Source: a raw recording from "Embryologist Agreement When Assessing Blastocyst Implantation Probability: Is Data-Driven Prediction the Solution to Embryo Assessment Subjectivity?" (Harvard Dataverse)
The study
The deposit holds 143 time-lapse recordings, each of one human IVF embryo. Its spreadsheets show that embryologists and a model graded the videos for implantation probability. There are no treatment or control groups.

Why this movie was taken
It is one recording of this collection, gathered so that embryos could be assessed from video; it was not chosen for any event and may be uneventful. One living embryo lies in a round microwell of a time-lapse incubator (EmbryoScope-type, inferred). Grey is label-free transmitted light at one focal plane, with no fluorescent marker; the large ring is the well wall. There are 452 frames, about 15.1 min apart, from 0.4 h to 113.9 h on the instrument's clock (zero not stated; inferred: insemination). Frame 100 = 25.2 h, 200 = 50.5 h, 300 = 75.9 h, 400 = 100.9 h. Pixel size, insemination method and culture conditions are unknown; no stimulus or treatment is recorded. Well and time labels were blanked, frames shrunk to 360 px with one fixed linear contrast, and no registration was done. A final stretch with no embryo in view was cut. Abrupt whole-field changes of position, focus or brightness are probably instrument or dish handling.

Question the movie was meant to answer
How does this embryo's appearance change over the recording, and when, as a basis for judging its implantation potential?

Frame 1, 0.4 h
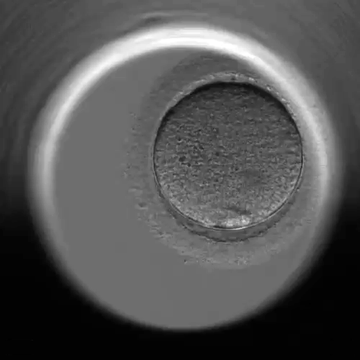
This is a single human egg at the very start of development, a cell that must complete meiosis, combine two parental genomes and then divide without growing. Its granular cytoplasm holds the mitochondria, maternal mRNA and proteins that, in human embryos generally, run development until the embryonic genome takes over at around the four- to eight-cell stage. Around it lies the zona pellucida, a glycoprotein coat that limits sperm entry and later holds the blastomeres together. In a normal course, sperm-triggered calcium oscillations release the second polar body, two pronuclei form and break down, and cleavage leads to compaction and a blastocyst by about day 5. The recording tests whether and when this embryo passes those steps, as clues to its implantation potential.

At 0.4 h the egg is one round, undivided cell nearly filling its coat, with little perivitelline space along most of its edge. Its cytoplasm is fairly even, with slightly coarser granules on one side, and I see no pronuclei, as expected this early. No polar body is clear in this focal plane, so meiotic stage and fertilization cannot be confirmed. The pale, grainy halo is the zona, perhaps with residual cumulus matrix; the absence of surrounding cumulus cells suggests the egg was stripped, probably for sperm injection.

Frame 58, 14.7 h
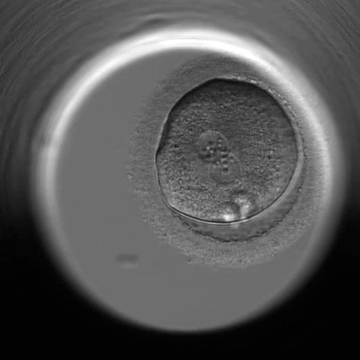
The egg has been fertilized and is now a zygote bringing two parental genomes together. A single bright patch at its margin becomes a cluster of distinct lobes when a new one appears within 15 minutes at 3.4 h and then persists. That timing fits release of the second polar body beside the first, although both would be out of focus here. One faint pronucleus shows by 7.4 h, and two small ones already lie in contact by 8.0 h; by 12.5 h they are enlarged near the cell's centre. In human zygotes generally, dynein draws pronuclei together along sperm-centrosome microtubules while their DNA replicates. Nucleolar precursor bodies are scattered through both pronuclei at 12.5 h, but by 14.7 h they crowd toward the shared border. In other work, chromatin clusters with them there, which may limit chromosome loss when the envelopes break down. Both envelopes remain intact here.

The coarse granule patch has dispersed by 7.4 h, so the cytoplasm has probably reorganized. The cell has also drawn back from part of its coat and flattened along one side, probably through cortical contraction.

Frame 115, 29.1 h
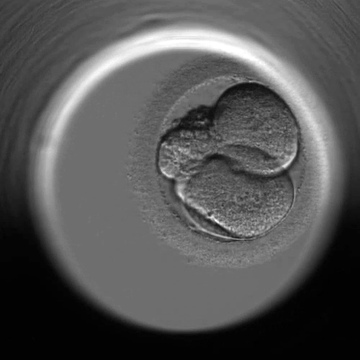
The embryo has completed its first mitosis, and fragmentation begins as soon as the cell splits. The pronuclei stay together and pivot into line with the putative polar bodies by 22.0 h. Their precursor bodies do not stay confined to the shared border, so the alignment noted at 14.7 h was incomplete or temporary. By 24.3 h the envelopes are fading and the cell has rounded up; they are gone half an hour later and do not return, consistent with CDK1-driven mitotic entry rather than a focus shift. A furrow indents one side at 26.3 h, and two similar-sized, smooth blastomeres overlap by 26.6 h. Breakdown to cleavage therefore takes about 2.3 h, and the two-cell time matches other human embryos (about 27 h; PMC9883889).

Within another 15 minutes dark granular vesicles appear along the cleft, on the side opposite the first indentation, and by 27.3 h they form a clump outside both cells. One blastomere then pushes out a broad granular lobe, still attached at 29.1 h, and both cells are distorted. Cortical actomyosin instability around cytokinesis probably drives this, though an irregular further division is possible. Lost cytoplasm can deplete mitochondria and maternal factors; in other embryos heavy fragmentation lowers implantation potential, but some fragments are reabsorbed.

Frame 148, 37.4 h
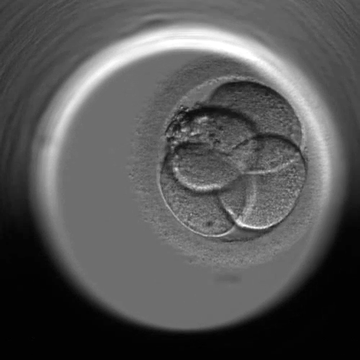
The embryo has completed its second round of cleavage, with both blastomeres dividing almost together. The large granular lobe seen at 29.1 h is drawn back into its blastomere by about 31.4 h, leaving granular cytoplasm at that edge and a small cluster of true fragments outside. The distortion was therefore largely transient cortical activity, and the irregular third division I had considered is not supported.

Interphase nuclei are visible from 29.6 h, most clearly in the fragment-free blastomere. The other blastomere's nuclear area is less distinct and may be double at 33.1 h, but one plane cannot establish binucleation. Between 35.4 and 35.9 h both cells lose their nuclear outlines and become evenly granular, consistent with envelope breakdown at mitotic entry.

The fragment-bearing blastomere cleaves first, by 37.1 h, and its sister by 37.4 h, giving four overlapping blastomeres. Both cytokineses thus fall within about half an hour, after a two-cell stage of about 10.5 h. This timing is close to the averages in other human embryos (PMC9883889). The fragments remain beside one daughter.

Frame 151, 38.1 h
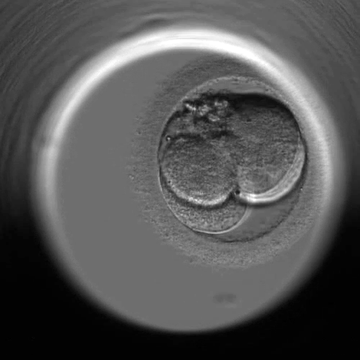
The four-cell embryo is repacking inside its coat rather than dividing again. Over about 45 minutes the two blastomeres on the side away from the fragments converge, their far edges drawing away from the zona until one lies almost over the other, while the other pair stays partly overlapping. Their nested margins are still separate at 38.1 h, so the apparent drop to two or three cells is projection, with no sign of fusion or reverse cleavage. The movement is progressive while the zona stays in place, which argues against a focus or handling jump.

The fragments and a small dark granule near the cleft shift in ways that do not fit simple rotation in the plane, so the cells are probably tilting and sliding over one another. Cortical relaxation after cytokinesis and cadherin-based adhesion could drive this within a round shell. In other human embryos, such movement often yields a tetrahedron, which increases cell contact and tends to favour later compaction; one plane cannot confirm it here. The fragment cluster persists.

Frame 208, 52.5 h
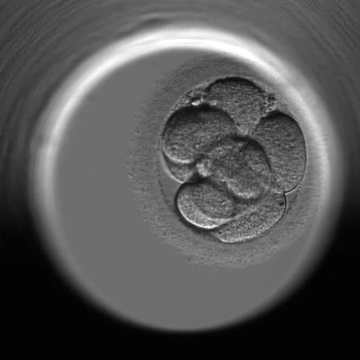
The embryo has passed through a long four-cell interphase and then a rapid third cleavage. From 38.1 to 49.5 h its cells only slide slowly, probably while replicating DNA and building transcripts for genome activation, which these images cannot show. Around 50.0 to 50.5 h the overlapping pair slides apart and four rounded profiles stand clear, so this is repacking, perhaps with mitotic rounding, rather than division.

New outlines appear first at 50.7 h, and by 51.5 h six cell profiles are distinct with a seventh partly hidden behind one of them. Most cytokineses therefore fall within about an hour. After roughly 13 h at four cells, this fairly synchronous progress is a favourable sign in other human embryos; cell-cycle control appears sound, though chromosome segregation is not visible. By 52.5 h overlapping margins suggest an eighth cell, but one plane cannot confirm it.

The cells remain separated by deep clefts, so compaction has not begun. The fragment cluster now appears as small clumps flanking one blastomere, probably dispersed between cells or partly reabsorbed, making the early fragmentation look milder.

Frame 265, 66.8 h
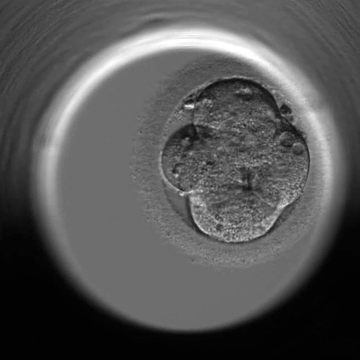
The embryo has stopped behaving like loosely packed blastomeres and has begun to compact. From 52.5 to 58.8 h its rounded cells settle into a ring around overlapping central cells. The fastest change follows between 59.5 and 61.1 h, when facing membranes straighten against one another, most central outlines fade, and a cell beside the fragments draws away from the zona, opening a gap. By 64.3 h most of the mass has a single smooth outline. E-cadherin adhesion and actomyosin tension at the free surfaces probably drive this, preparing cells for polarity and later trophectoderm fate.

Compaction is incomplete: one side lobe remains notched, and a dark crevice persists where several cells meet. It is early for human embryos, which in one time-lapse series began compacting at about 79 h on average, with wide variation (PMC9883889), and I see no clear new round of division beforehand. Fragments stay outside the mass. By 66.8 h two small round vesicles appear at its margin, possibly vacuoles or trapped fragments; their significance is uncertain.

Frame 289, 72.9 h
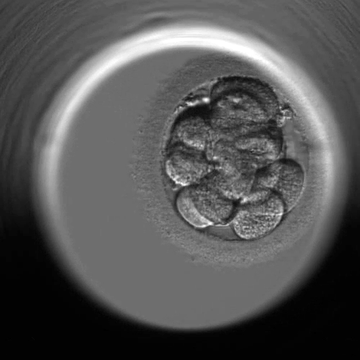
The embryo has reversed its early compaction and is undergoing its fourth round of cleavage. At 67.8 h the blastomere carrying the two vesicles regains a sharp border, and by 68.9 h it bulges away from the mass. Cells then shift and overlap until 70.4 h, when a broad, smooth cell lies at the side away from the fragments. It keeps that form until 71.1 h, and by 71.4 h smaller rounded cells occupy its place, the clearest cleavage of the series. By 72.9 h at least eight or nine profiles are distinct, with more probably hidden.

Mitotic rounding probably drives this loosening, as cortical tension rises and cadherin contacts weaken. The contact seen at 66.8 h was therefore transient adhesion, not stable compaction. In other human embryos such partial compaction often relaxes for division and re-forms later.

The divisions look staggered, some 17 to 22 h after the third cleavage. A notch and furrow-like line at 69.4 to 69.9 h are gone by 70.1 h, so repacking or incomplete cleavage cannot be separated there. Fragments remain outside the cells; the vesicles are no longer recognizable.

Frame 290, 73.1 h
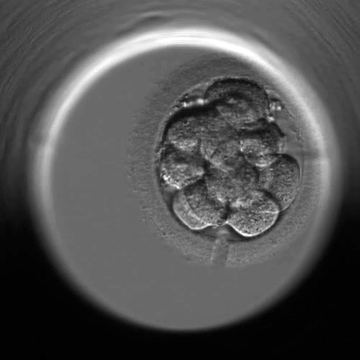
The embryo's coat has been breached: within one 15-minute interval a straight-walled channel has appeared through the full thickness of the zona, opposite the cleft between two outer blastomeres. An embryo at this stage has no known way to cut so clean a gap; natural hatching comes later, after blastocyst expansion and enzymatic thinning. This is probably laser-assisted hatching at the day-3 check, although none is recorded, and the simultaneous shift of the whole well fits dish handling. The channel also confirms that the wide, grainy halo is zona.

The blastomeres beside the opening keep smooth, intact margins, and no cell is obviously missing, so biopsy or lysis is not supported. Some central outlines differ, but tilt or refocusing could explain this, so I cannot claim new division. The gap removes local restraint: in other opened embryos, trophectoderm often herniates through such a hole early, before the zona thins fully.

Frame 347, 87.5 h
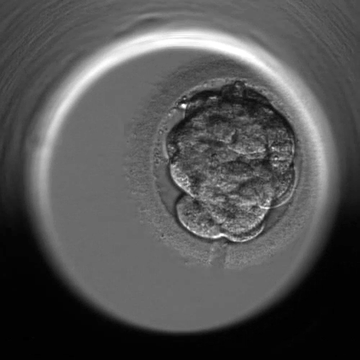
The embryo compacts a second time, then opens and loses a space between its cells. By 75.4 to 77.9 h the blastomeres have flattened together and most inner outlines are gone, with a few outer lobes still notched, so adhesion has re-formed after the division-linked loosening.

Rounded cells regain their outlines by 79.7 h, and clear, granule-free pockets show among them by 80.4 h and merge into a central space by 82.7 h, when the cells ring it and the embryo nearly fills its coat. Precocious cavitation is possible: in other embryos, ion pumping draws in water while tight junctions hold it. Loosening before another round of division would also separate rounded cells around a passive gap, and the two cannot be told apart here.

The space closes fast. New membranes cross it at 82.9 h, only narrow clefts remain by 83.2 h, and smaller, angular profiles crowd the centre afterwards, so renewed division and repacking probably displace it, with or without leakage. By 86.2 h small lobes bulge at the margin, and by 87.5 h no cavity is visible and the mass has pulled away from part of the zona. Two lobes lie near the zona channel, but none has passed through it.

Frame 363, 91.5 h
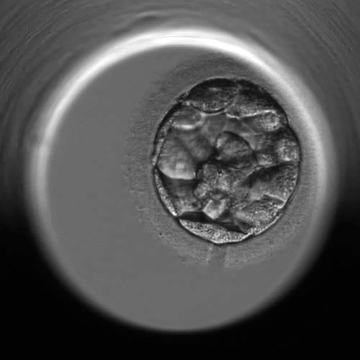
The embryo is cavitating again, this time while its outer cells join into a continuous epithelium. A smooth lobe first bulges beside the cleft at 88.2 h. From 88.7 to 89.5 h inner outlines reappear and clefts open, and by 90.2 h clear spaces separate the cells. By 91.5 h outer cells have flattened against the zona, the notches are gone and the perivitelline space is filled.

Probably Na⁺/K⁺-ATPase draws water inward while tight junctions seal the rim, the start of trophectoderm function. The fluid still lies in several pockets, which in mouse embryos later merge into one blastocoel. Here the outer cells flatten and the spaces persist, unlike at 82.7 h, when rounded, notched cells ringed a space that vanished within half an hour; the earlier event therefore stays ambiguous.

Granular, clustered cells remain centrally, but inner cell mass cannot be assigned. A rounded cell protruding at 89.5 h is drawn into the rim, perhaps after mitosis. The zona is not visibly thinner, and a flattened cell spans the channel without herniating.

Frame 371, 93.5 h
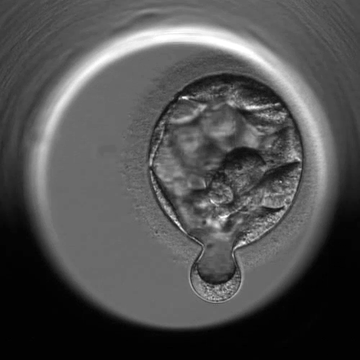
The embryo has begun to hatch early, pushing its outer epithelium through the channel in the zona. The flattened cell spanning the opening forms a small tip at 91.8 h, which becomes a granular bleb by 92.3 h and passes beyond the zona by 92.8 h. The fastest advance follows: by 93.3 h clear fluid fills the neck and bulb, capped by a crescent of granular cytoplasm, and by 93.5 h the bulb has grown only slightly more.

Cavity pressure probably drives this, with cytoplasm yielding first and the lumen following. The embryo inside the zona also widens slightly rather than collapsing, so fluid uptake appears to outpace any leak. This strengthens the reading of a pumping, sealed trophectoderm and fits a laser-made opening.

Inside, clear spaces broaden as the cavity probably merges, while rounded cells stay clustered near the centre; they could include inner cell mass, but that remains unproven. The narrow neck could later pinch the emerging tissue, but no break in its margin shows yet.

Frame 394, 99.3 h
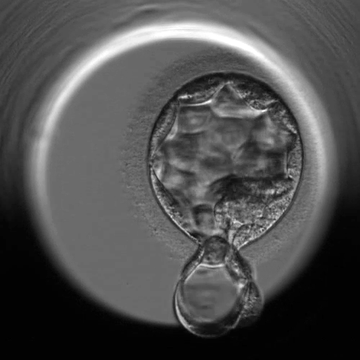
The embryo is becoming a blastocyst, with one broad cavity and a probable inner cell mass, while its hatching bulb empties and refills. The rounded central cells persist until 98.3 h but settle progressively against the wall beside the channel, and by 99.3 h they form one granular mass with a flattened edge facing the fluid. Adhesion probably gathers them as the pockets merge; fate remains unproven without markers. Thin polygonal outlines across the cavity fit a stretched trophectoderm.

The bulb enlarges slightly until about 94.5 h and stays inflated until 95.3 h, when a cell bulges into the neck beside it. Within the next 15 minutes it empties, and by 95.5 h it is small and filled with granular cytoplasm crossed by a boundary. Since the main cavity does not shrink, local leakage, contraction, or rounding and division of the cap cell is likelier than general failure. Several lobes follow at 96.8 to 97.3 h, and the fastest regrowth comes after 98.3 h, giving a larger fluid-filled bulb lined by several cells.

Hatching therefore advances in pulses through a narrow neck. Cells now crowd that neck, and the mass nearby could be squeezed if drawn through.

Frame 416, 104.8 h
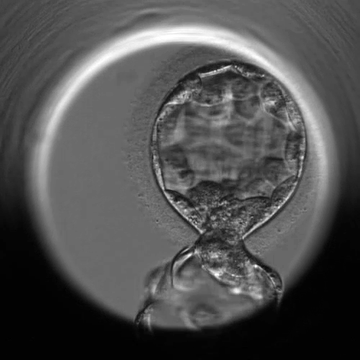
The embryo is now hatching with its probable inner cell mass caught in the zona channel. The cells crowding the neck part by 100.3 to 101.1 h, leaving a clear passage that probably joins the two cavities, and the bulb broadens. Between 101.6 and 101.8 h the bulb suddenly becomes shallower, with folded or rounded cells inside, but it refills by 103.1 h, another pulse of partial collapse and recovery.

Meanwhile a dark, rounded granular cell or cluster projects into the main cavity from 101.3 h, moves in from the wall, and rests on the granular mass by 104.3 h. It could be an inner cell or a shed or dying one. The mass slides to the neck by 103.1 h, sends a tongue through at 103.8 h, and straddles the opening in an hourglass by 104.8 h. The unconfined bulb probably expands more easily than the zona-bound part, while adhesion to moving trophectoderm pulls the mass along. The zona-bound part also shifts away from the bulb, perhaps because the bulb pushes on the well wall.

The squeezing I anticipated is now occurring, but the mass remains continuous. In other embryos such trapping has been proposed to split the inner cell mass and cause twinning, but a series of biopsied human blastocysts found no excess twinning (PMC5760060).

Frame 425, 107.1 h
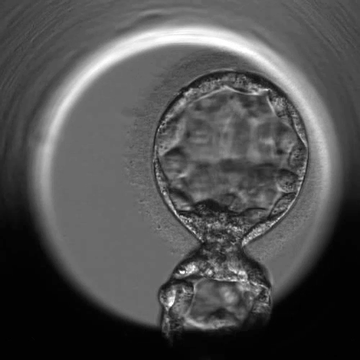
The hatching embryo lodges more of its probable inner cell mass outside the zona, then its emerged cavity partly collapses. From 104.8 to 106.4 h the tongue beyond the channel broadens from an oblique lobe into a cap with a sharp, flattened face toward the fluid, while the part inside grows shallower, so cells have probably moved outward. The mass remains one hourglass across the neck.

Between 106.4 and 106.6 h the bulb shrinks abruptly, and its trophectoderm goes from stretched sheets to thick, rounded cells around a small lumen. Actomyosin contraction or a junctional leak could expel fluid this fast. The lumen is already larger by 107.1 h, so pumping and sealing probably persist.

The zona-bound cavity barely changes, which suggests the mass now plugs the passage that appeared open at 101.1 h and isolates the two cavities. As the bulb shrinks, the zona-bound part slides back toward it, supporting the earlier idea that the bulb was pushing on the well wall.

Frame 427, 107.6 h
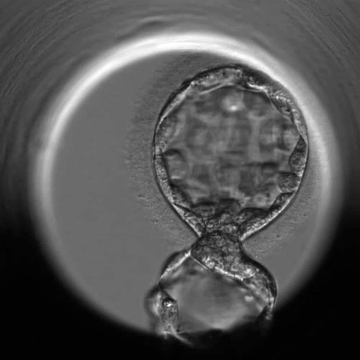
The hatching embryo is refilling its emerged cavity, and the probable inner cell mass is swinging to one side of it. Within half an hour the bulb's lumen widens steadily and the thick, rounded trophectoderm around it thins back into sheets. Continued ion pumping across a resealed epithelium probably drives this, which favours transient leakage or contraction over lasting damage at 106.6 h.

The mass's blunt cap has become an oblique wedge, its smooth face sloping from the neck along one bulb wall, while the opposite wall is now thin. Swelling fluid and stretching trophectoderm probably tilt it. By 107.6 h a curved boundary in the neck separates it from darker, more distinct cells inside the zona. Most of the mass may therefore have passed out, leaving mainly trophectoderm behind, but sharper focus or the start of a split could look similar.

The zona-bound cavity keeps its size, supporting a plugged neck, and that part slides away from the bulb again, as expected if the refilling bulb pushes on the well wall.

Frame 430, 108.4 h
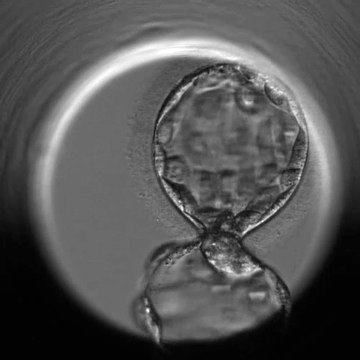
The hatching embryo keeps inflating its emerged bulb while the probable inner cell mass gathers into a compact body just outside the zona. From 107.6 to 108.4 h the bulb's lumen widens and its trophectoderm stretches thinner, especially along the wall the mass had been lining. The oblique wedge withdraws from that wall, rounding progressively into a smooth-edged oval that hangs from the neck. Cell–cell adhesion and cortical tension probably round it up as the swelling epithelium spreads away from it, although rotation could exaggerate the change.

A narrow waist now separates this oval from a smaller, darker clump on the zona side. This favours most of the mass having passed out, but whether the clump is trophectoderm or a stranded remnant, the start of a split, remains unresolved.

The zona-bound cavity keeps its size while the bulb grows, so the gain probably comes from local ion and water transport rather than fluid passing through the neck.

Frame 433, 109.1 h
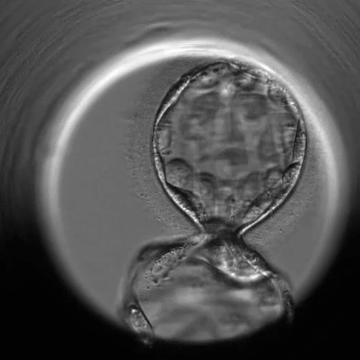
The hatching embryo is still inflating its emerged bulb while the probable inner cell mass spreads against one wall. From 108.4 to 108.9 h the compact oval loses its sharp free side, and by 109.1 h it is a broader cushion with a smooth, curved face toward the fluid and fine, membrane-like lines crossing it. Its rounding was therefore temporary; adhesion to the stretching trophectoderm probably pulls it flat, although a tilt of the bulb could widen its profile.

The darker clump on the zona side shrinks into the neck and is no longer distinct by 108.9 h, leaving a smooth dark arc across the entrance. Those cells were probably drawn outward or flattened, which weakens the idea of a stranded remnant or split, but the dark neck could hide some.

The bulb's far wall moves outward while the zona-bound cavity hardly changes, so local fluid uptake probably continues. Rounded cells lining that cavity near the neck look more distinct, perhaps through thickening or sharper focus.

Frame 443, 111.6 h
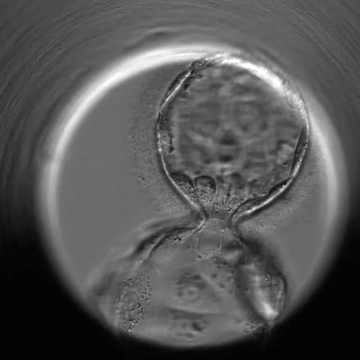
The hatching embryo keeps expanding its emerged bulb and drawing cells out to line it, while the zona-bound part holds its size. The bulb widens by about a fifth from 109.1 h. At 109.9 h a dark, rounded lobe protrudes from the neck into the bulb; by 110.1 to 110.4 h it is a cell with a visible nucleus, and by 111.6 h it lies farther out as part of a thin sheet of broad, nucleated cells, probably trophectoderm stretched by fluid. This supports the idea that cells in the dark neck were drawn outward rather than left behind.

The probable inner cell mass, the cushion seen at 109.1 h, lengthens into a thick lens along one bulb wall and moves away from the neck without scattering. Stretching trophectoderm probably carries it, though tilt could alter its outline. Its compact, granular build still fits inner cell mass, but thickened trophectoderm could look alike.

On the zona side, cells beside the neck form a scalloped row of domed profiles facing the cavity. The neck clears, but fine curved membranes still span it, so the cavities may remain separate. The zona-bound part slides farther against the well wall, as expected if the growing bulb pushes it.

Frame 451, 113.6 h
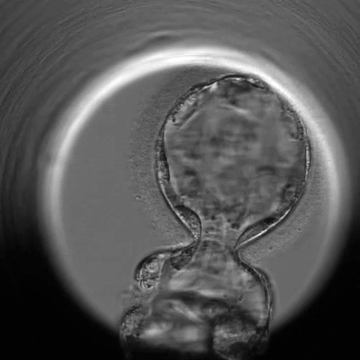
The hatching embryo draws cells out through the neck, then its emerged part collapses abruptly. From 112.4 to 112.9 h the domed cells on the zona side bunch at the opening and their membranes stretch through it into the bulb. By 113.4 h a granular, nucleated cell lies just outside, while domed cells still flank the inner rim. Tension from the expanding outer trophectoderm probably pulls them through.

The lens on the bulb wall meanwhile shortens into a dark, rounded clump by 112.4 h and settles at the bulb's far side. It does so while the surrounding sheets are still thin, so it is not simply folded by the later collapse, and inner cell mass remains its likeliest identity.

Between 113.4 and 113.6 h the bulb narrows by about a quarter and its thin sheets become thick, folded lobes, probably through contraction or a junctional leak, as at 106.6 h. The zona-bound part keeps its size within about 5%; the cavities may still be separated, or the zona may simply hold that part in shape. It also slides back toward the bulb, fitting a bulb that had been pushing on the well wall. Recovery is not yet visible.

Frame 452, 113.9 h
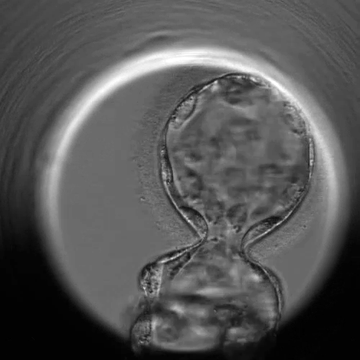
The hatching embryo is starting to recover from the collapse, re-spreading the epithelium of its emerged bulb within 15 minutes. Beside the neck, the granular trophectoderm lobe that had rounded up is drawn into a column, the cell next to it thins to a narrow wedge, and the outer wall bows outward as a smoother sheet. Relaxing cortical actomyosin and renewed ion-driven water entry probably act together, as in the refilling after 106.6 h, although the bulb is hardly wider yet, folds remain, and its far end is too shaded to judge its volume.

The zona-bound cavity stays about the same size. The transverse membranes in the neck are less distinct, but strands remain, so whether the cavities connect is unresolved. Domed cells flank both sides of the inner rim, with darker profiles between them.

The embryo ends as a living, partly hatched blastocyst. Repeated re-expansion suggests working trophectoderm. The inner cell mass, important for implantation potential, is probably the clump at the bulb's far side, but that is now less distinct behind the folds and cannot be graded.

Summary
This embryo divides without growing, then uses adhesion and ion-driven fluid transport to build a blastocyst. A lobe that may be the second polar body appears at 3.4 h and two pronuclei by 8.0 h. Two cells are present at 26.6 h, four at 37.4 h and at least six by 51.5 h. Fragments appear within 15 minutes of the first cleavage (26.8 h); a granular lobe is later drawn back into its cell.

Cells compact quickly at 59.5–61.1 h, loosen during division by 72.9 h, and compact again by 77.9 h. A straight zona channel, probably laser-made, appears at 73.1 h. A space opens by 82.7 h and closes by 83.2 h as smaller cells appear; lasting cavitation at 90.2–91.5 h accompanies a continuous outer epithelium, probably trophectoderm sealing and pumping fluid.

The embryo herniates through the channel from 91.8 h and has one broad cavity by 99.3 h. A granular mass, probably inner cell mass, enters the neck and passes largely outside at 103.8–108.4 h. It then flattens along the bulb wall and rounds into a dark clump by 112.4 h. The emerged bulb repeatedly shrinks and refills; after collapse at 113.6 h, it begins re-spreading by 113.9 h.

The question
The movie answers the appearance and timing clearly, but implantation potential only partly. Favourable signs are two pronuclei (8.0 h), near-synchronous early cleavages (37.1–37.4, 50.7–51.5 h), a probable working trophectoderm (91.5, 99.3 h) and recovery from each earlier collapse. Cautions are early fragmentation (26.8–29.1 h), reversed compaction (66.8–72.9 h), a lost intercellular space (82.7–83.2 h) and repeated collapse of the bulb (95.5, 101.8, 106.6, 113.6 h). Spontaneous blastocyst collapse has been linked to lower euploidy and ongoing pregnancy rates (PMC10546075), though an artificially opened zona makes this case hard to compare. Inner-cell-mass trapping (104.8–107.6 h) looks alarming, but one human series found no effect on pregnancy or twinning (PMC5760060). Hatching probably reflects the opening, so its early onset should not score as vigour. The inner cell mass is plausible from 99.3 h but cannot be graded at 113.9 h. Ploidy and implantation outcome are not shown.

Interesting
1. The embryo forms and loses a space before lasting cavitation (80.4–91.5 h). Pumping may have started before junctions sealed, or cells loosening before division may have left a passive gap; its closure within half an hour as smaller cells appear fits either. Confidence is moderate for the reversal, low for its cause. Imaging tracer exclusion in donated research embryos, with later ZO-1 staining, would test sealing.

2. The bulb narrows by about a third at 106.6 h and a quarter at 113.6 h while the zona-bound part changes by about 5% or less. Cells in the neck may separate two fluid compartments; alternatively, zona support resists shrinkage. I am confident of the unequal response, less so of isolation. Dye injected into one cavity, with three-dimensional imaging, would distinguish these.

3. The granular mass deforms through the neck, rounds up, flattens along the bulb wall and rounds again without visibly splitting (103.8–112.4 h). An inner cell mass may thus survive squeezing as one cohesive tissue, or part of this could be thickened trophectoderm. Confidence is moderate in its continuity, lower in its identity. NANOG, GATA6 and GATA3 staining, comparing opening positions, would test this.

